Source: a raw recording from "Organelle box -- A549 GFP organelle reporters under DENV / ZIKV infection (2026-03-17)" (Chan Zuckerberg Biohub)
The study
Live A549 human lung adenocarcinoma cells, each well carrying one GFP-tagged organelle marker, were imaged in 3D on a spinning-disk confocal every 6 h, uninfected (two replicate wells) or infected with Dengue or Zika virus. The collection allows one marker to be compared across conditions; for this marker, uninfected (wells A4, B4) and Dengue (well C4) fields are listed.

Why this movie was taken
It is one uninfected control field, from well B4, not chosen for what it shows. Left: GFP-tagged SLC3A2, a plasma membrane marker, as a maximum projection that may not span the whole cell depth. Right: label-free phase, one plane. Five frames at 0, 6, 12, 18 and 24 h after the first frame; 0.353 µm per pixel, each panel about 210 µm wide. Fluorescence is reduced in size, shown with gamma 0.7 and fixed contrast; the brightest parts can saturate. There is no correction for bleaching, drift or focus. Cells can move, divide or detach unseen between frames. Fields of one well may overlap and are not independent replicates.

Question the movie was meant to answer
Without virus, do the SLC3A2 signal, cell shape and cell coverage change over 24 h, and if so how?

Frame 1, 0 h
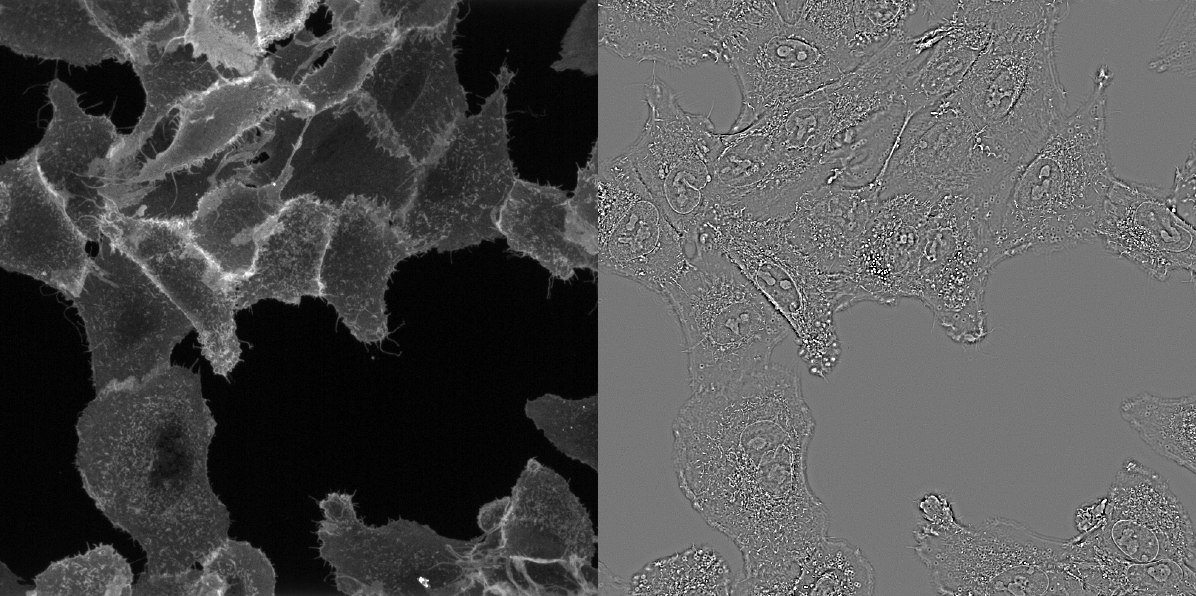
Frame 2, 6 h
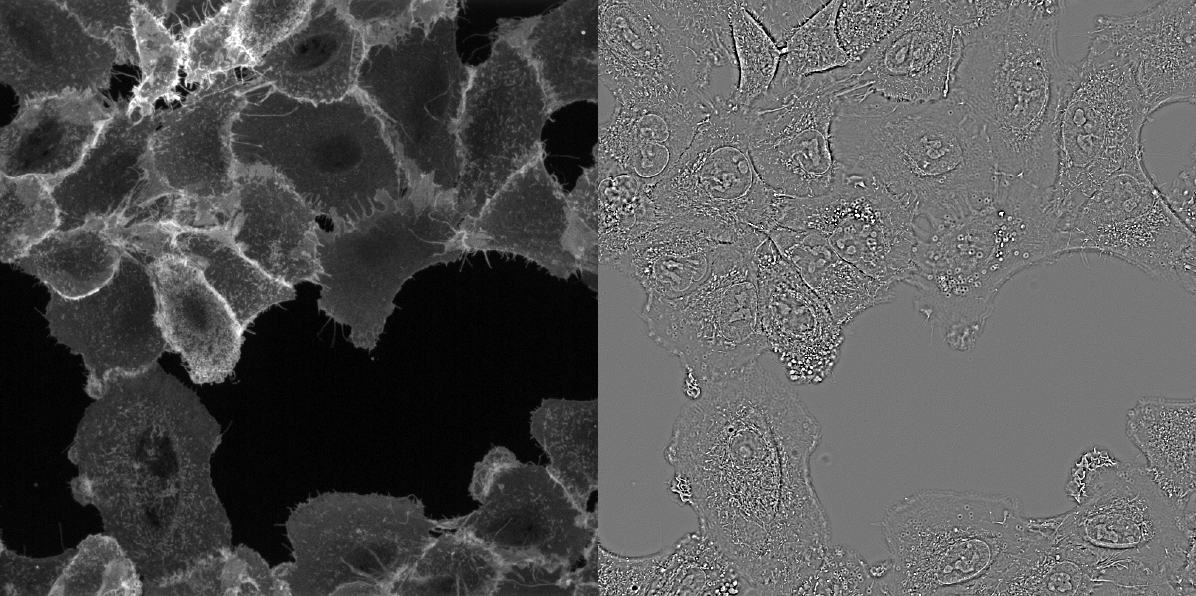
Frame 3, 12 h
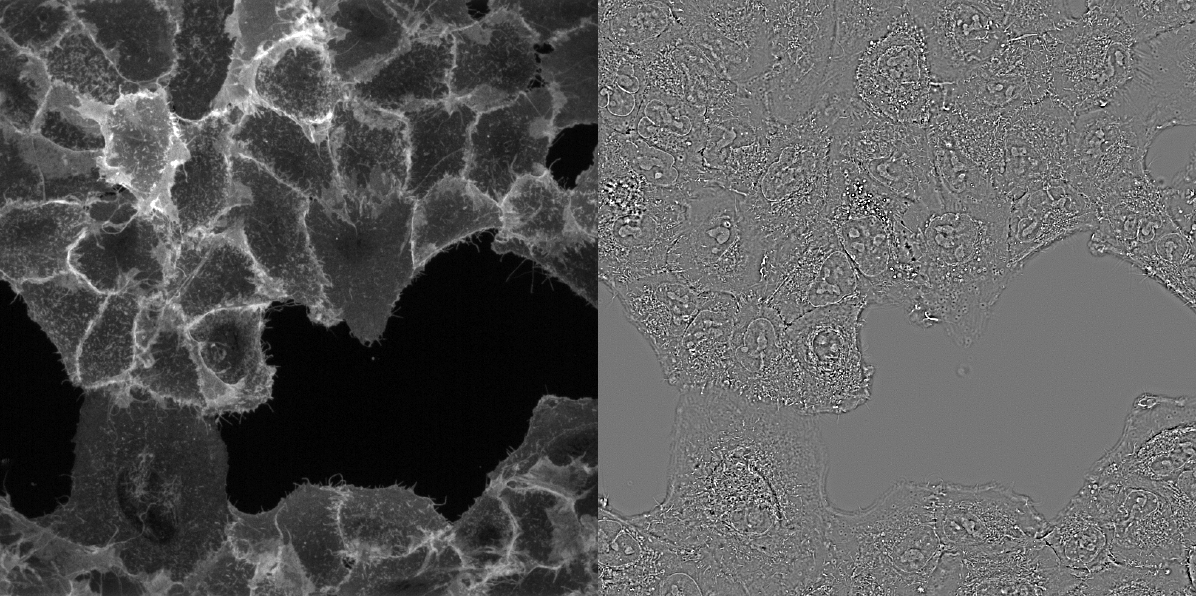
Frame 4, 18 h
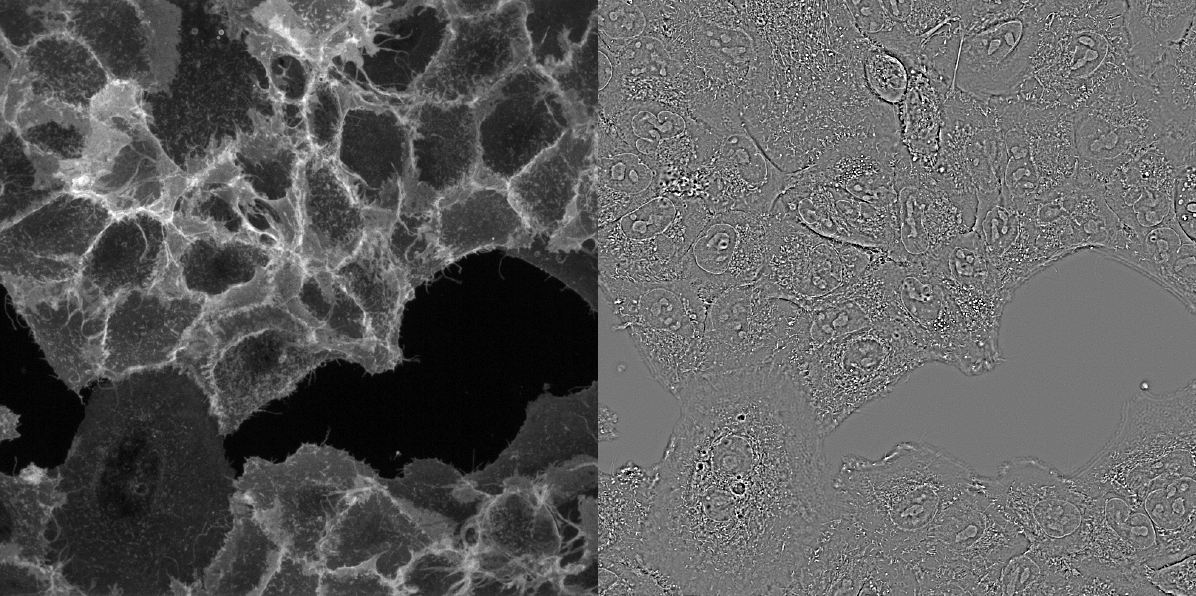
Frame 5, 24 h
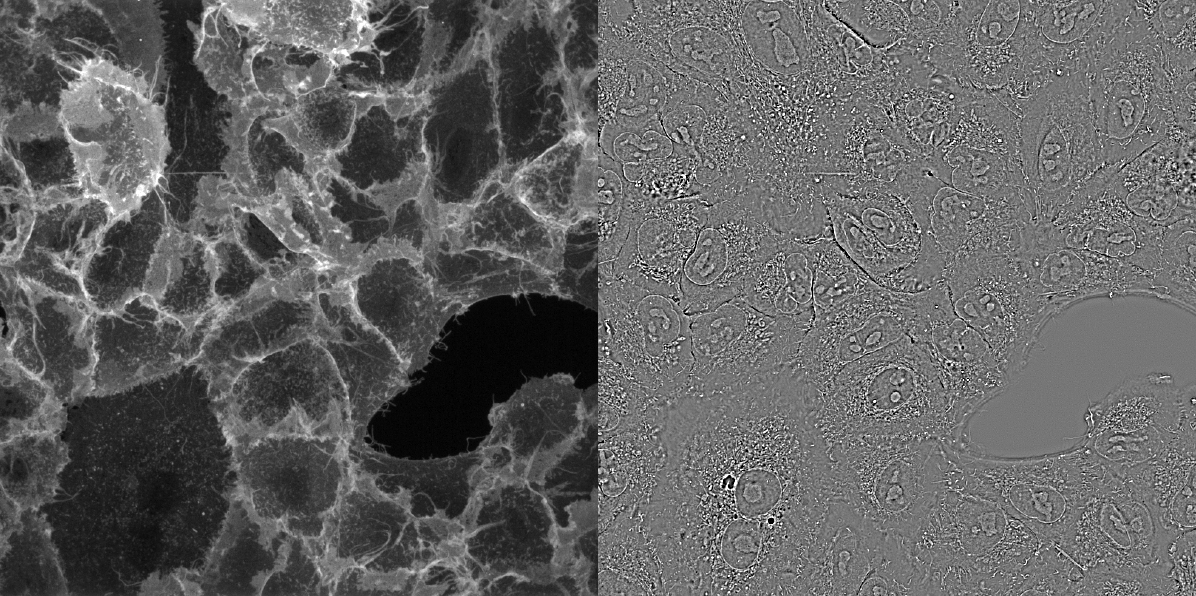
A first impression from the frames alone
A probably binucleate cell stays put, spreads and loses projected SLC3A2 while its neighbours pack and brighten. Seen: over 24 h this cell barely moves, widens to about 1.5 times its starting area and dims to about half, while the borders around it become denser and brighter. Its top changes from ridged to nearly smooth with sparse dots. It remains very large in a sheet where covered area per nucleus is shrinking. Inference: it may be a polyploid or senescent-like cell that resists compaction and draws a fixed pool of membrane over a wider surface. Lower SLC3A2 synthesis or a cell top outside the projected depth are alternatives. As earlier notes estimate, signal summed over the outline falls only about a quarter, so dilution explains much of the dimming but not clearly all.

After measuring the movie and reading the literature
Large two-nucleus cell spreads and dims
One large cell with two nuclei spread to about 1.5 times its visible area while its membrane label dimmed to about half; why is not settled, and having two nuclei is not shown to matter, because a pair of cells without two nuclei each did much the same.

The cause cannot be settled here: there is no full-depth signal, membrane dye or marker of DNA content or senescence, and the one general test I could run did not support the leading explanation.

What is seen is one cell in one movie. It lies below the main island and has two nuclei, clear at 0, 18 and 24 h. Its visible area rises from 2656 to at least 3925 µm², and its typical label falls from 130 to 63. The field does not fade: mean cell signal rises from 169 to 212, although the dimmest tenth of cell tops, which includes this cell, falls 10%. Bleaching is not the main reason. The neighbours brighten mainly at borders and overlaps.

Three details of the first description change. The outline stays put, but the nuclei travel about 23 µm. Fine contrast relative to brightness is unchanged, so 'smooth' is partly a dimmer picture. Each nucleus is of ordinary size.

Thinning of a fixed amount of label by spreading fits the net change: signal times area is only 10 to 22% lower, and part of the cell is hidden at 18 and 24 h. It fits the order poorly, because 40% of the brightness is gone by 12 h when visible area has grown only 14%.

Other cells give a mixed answer. Of four outlined objects, counting this one, two spread and dimmed, one dimmed without visible spreading and one spread without lasting dimming. The second that spread and dimmed is a pair of one-nucleus cells in the Dengue well; its sum is 15% down at 18 h but 43% down at 24 h, when it is cut by the edge. Over nine automatic steps, area and brightness changes showed no inverse relation (Spearman 0.18, p 0.64). All nine touch the edge, so the test is weak, but it gives the idea no support.

Two nuclei are not shown to matter: one binucleate giant dims and the other, already dim, does not. Infection of single cells is unknown.

Could the data form have made this? A maximum projection keeps only the brightest plane and may miss the cell top; a change in height could produce part or, less likely, all of the dimming. Summed projection is not total protein. Cropping at the image edge biases area and sum, and hand outlines add error. Display gamma was inverted.

There is no source paper. The nearest opened paper describes flattened polynucleate A549 cells after a drug (PMC6199859). What remains new is one untreated cell's time course. Spreading with thinning is about 45% likely, a true fall in SLC3A2 28%, changed depth 18%, the binucleate state 5%.

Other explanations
1. A real fall in tagged SLC3A2 (synthesis, turnover or unstable reporter expression), about 28%. For: 40% dimming with 14% area gain by 12 h; a large cell with one visible nucleus in A4_4 fell 41.5 to 28.2 in 12 h at unchanged visible area (3755 to 3787 µm²), then 26.3 at 18 h with visible area 3143 (cut by the left edge). Against: the target's summed signal is flat from 12 to 24 h.
2. Changed height or focus, so the projection misses the top, about 18%. For: dark patches over nuclei, changing nuclear sharpness; the dimmest tops of the field also fell 10%. Against: relative fine contrast stays 0.13 to 0.15; median tops rise. Not excluded.
3. Binucleate, polyploid or senescent-like state as cause, about 5%. Against: the A4_1 binucleate giant grew in visible area 1543 to 2621 µm² with core 20.9, 18.7, 20.6 (cut by the edge), and cells without two nuclei dim. With 2 binucleate giants, 1 dimming and 1 not, no rule can be drawn.
4. Bleaching, illumination, saturation or display as main cause, about 2%: field brightness rises; the dark bottom rows are narrow.
5. Identity switch or hidden area under neighbours, about 2%: outline and contacts look continuous, but gaps are 6 h.

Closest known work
Nearest opened: PMC6199859. A549 cells given staurosporine flatten, enlarge and become polyploid or polynucleate; a significant polynucleate giant fraction is described in treated but not untreated cultures. Same: cell line, flattening, several nuclei. Differs: drug-induced, far larger cells, no SLC3A2 and no tracking of label in one cell.
PMC3728925 (opened): spreading MDCK II cells draw membrane from reservoirs, and membrane is rougher before spreading. Same: reservoir idea. Differs: cell type, method, hours after seeding.
PMC7443568 (opened): topography changes membrane amount in the optical volume; there the dye DiD tracked it, but TCRζ and Lck did not. It cautions against reading SLC3A2 brightness as membrane amount.
Search results only, not opened: PMC5575107 (wrinkles as reservoir in neutrophils), PMC6773781 (CD98hc and proliferation), PMC10406903 (docetaxel-induced giant A549 cells).
Left as new: only the joint time course of area and SLC3A2 label in one untreated binucleate A549 cell.

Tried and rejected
Contaminated background boxes were replaced. Boxes for a flat cell inside the island gave 61 then 122 and did not stay on one identifiable cell; dropped. The cell above the target changed 95 to 91 by box over 6 h, with no matched area. The DENV_4 edge cell by box gave 68, 79, 65, 65, 41, not in step with its look, and is cut by the frame. The A4_4 box rose to 42 at 24 h under overlying bright structures. Frame registration follows cells, not the stage, so drift is not well measured. The area against brightness test did not support dilution as a general rule. Steps in it that go the other way: DENV_8, left group, area x1.53 with brightness x1.23; DENV_4, x1.12 with x1.18. Searches for SLC3A2 against cell size, density, ploidy or senescence gave no direct match.

